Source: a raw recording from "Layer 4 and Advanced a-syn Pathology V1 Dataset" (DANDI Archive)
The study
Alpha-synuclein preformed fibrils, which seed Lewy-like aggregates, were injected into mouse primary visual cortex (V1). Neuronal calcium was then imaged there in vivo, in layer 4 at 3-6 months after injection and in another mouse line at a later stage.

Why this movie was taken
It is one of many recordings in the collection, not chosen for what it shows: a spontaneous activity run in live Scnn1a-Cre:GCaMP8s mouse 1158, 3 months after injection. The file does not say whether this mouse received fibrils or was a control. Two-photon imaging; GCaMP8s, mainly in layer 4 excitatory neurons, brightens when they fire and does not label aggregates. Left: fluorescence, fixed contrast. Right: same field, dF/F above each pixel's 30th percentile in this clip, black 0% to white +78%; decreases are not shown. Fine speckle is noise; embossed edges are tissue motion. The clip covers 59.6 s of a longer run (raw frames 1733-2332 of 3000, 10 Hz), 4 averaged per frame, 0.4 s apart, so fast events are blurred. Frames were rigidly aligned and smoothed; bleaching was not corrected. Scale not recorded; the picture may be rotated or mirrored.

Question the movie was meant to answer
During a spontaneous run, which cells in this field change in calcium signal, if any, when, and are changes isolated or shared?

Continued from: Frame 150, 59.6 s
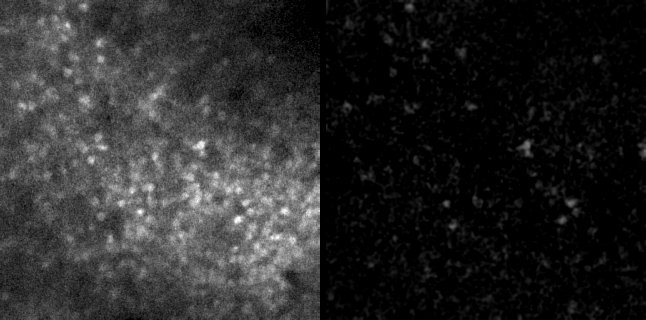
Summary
Layer 4 excitatory neurons receive thalamic input and excite one another. Their spikes admit calcium, which GCaMP8s reports as brightening that fades as calcium is cleared. Strong somatic activity was sparse and staggered for the first half minute. A few separated neurons were active at 0-2 s, and different cells took over by 4.8-6.4 s. Several lower-side neighbours were raised together at 10.4 s, followed by a lull around 12 s and two isolated onsets by 14.0 s. Activity then passed to the sparser end (15-19 s) and a mid-band pair (22-25 s). After tissue movements at 25-30 s, recruitment broadened: about 6 raised somata at 30.0 s became about 25 at 31.2 s and 35 at 35.2 s. They fell to about 15 by 36.4 s, recovered to about 27 at 38.8 s and dropped to 5 at 43.2 s. Scattered bursts followed, including a sparser-half neuron active from about 46 to 52 s and a brief dense-end grouping at 54.8-55.6 s. By 59.6 s only a few cells stood out. Beneath this, the whole tissue brightened and dimmed by up to about 15% within 0.4-1 s, probably from shared neuropil calcium: never-active somata kept the same contrast against their surroundings, as neither a brightness nor a focus change would predict.

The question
The movie answers this partly. Scattered neurons along the whole band change, mostly on their own time courses: the dense-end cell at 26.0-27.6 s is a clear isolated transient, and the two separated cells at 14.0 s stand out against a quiet field. Sharing occurs on two scales. Locally, neighbours overlap: lower-side cells at 10.4 s, the mid-band pair at 22-25 s, the sparser-end pair at 26.4-27.6 s and dense-end neurons at 33-36 s. Across the field, the average somatic signal rises and falls with the diffuse signal (r about 0.7), and more somata are raised together at 33-35 s than in any of 2,000 time-shifted shuffles. Onsets and decays remain unequal, so this is loose shared modulation, not one synchronous burst. Its cause is open. Focus shifts may have added cells around 30.8-35 s, and 0.4 s sampling cannot order spikes. Fibril effects cannot be judged: fibril seeding raised spontaneous activity in layer 2/3 of another cortical area (PMC8643497), but this mouse's treatment is unknown.

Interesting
1. The diffuse signal fluctuates across the whole field, and I think it is mainly neuropil activity (moderate to high confidence). In a run labelled as gratings from the same mouse, swings of similar size recur every 4.0 s, as expected if the stimulus cycle drives them. In layer 2/3 of V1, neuropil is coherent over at least 200 µm (PMC5519560). A co-expressed inert fluorophore, which should stay flat, would test it.

2. Broad recruitment at about 31-43 s followed tissue movement, and dense-end neurons overlapped for seconds. Arousal or running could drive both (low confidence; in darkness most V1 excitatory neurons did not respond to running, PMC5030095). The row above the band joined in at 30.4-31.2 s. Its somata were faintly visible before and followed separate courses, so co-activity is likelier than an axial shift alone. Pupil and running records with volumetric imaging could decide.

3. Some persistently bright somata barely registered in dF/F. They may carry more indicator or higher resting calcium; steady firing could also be hidden in the percentile baseline. The observation is fairly secure, the cause unknown. Fluorescence-lifetime calcium imaging, targeted recording of spikes, or a co-expressed reference fluorophore could distinguish these.

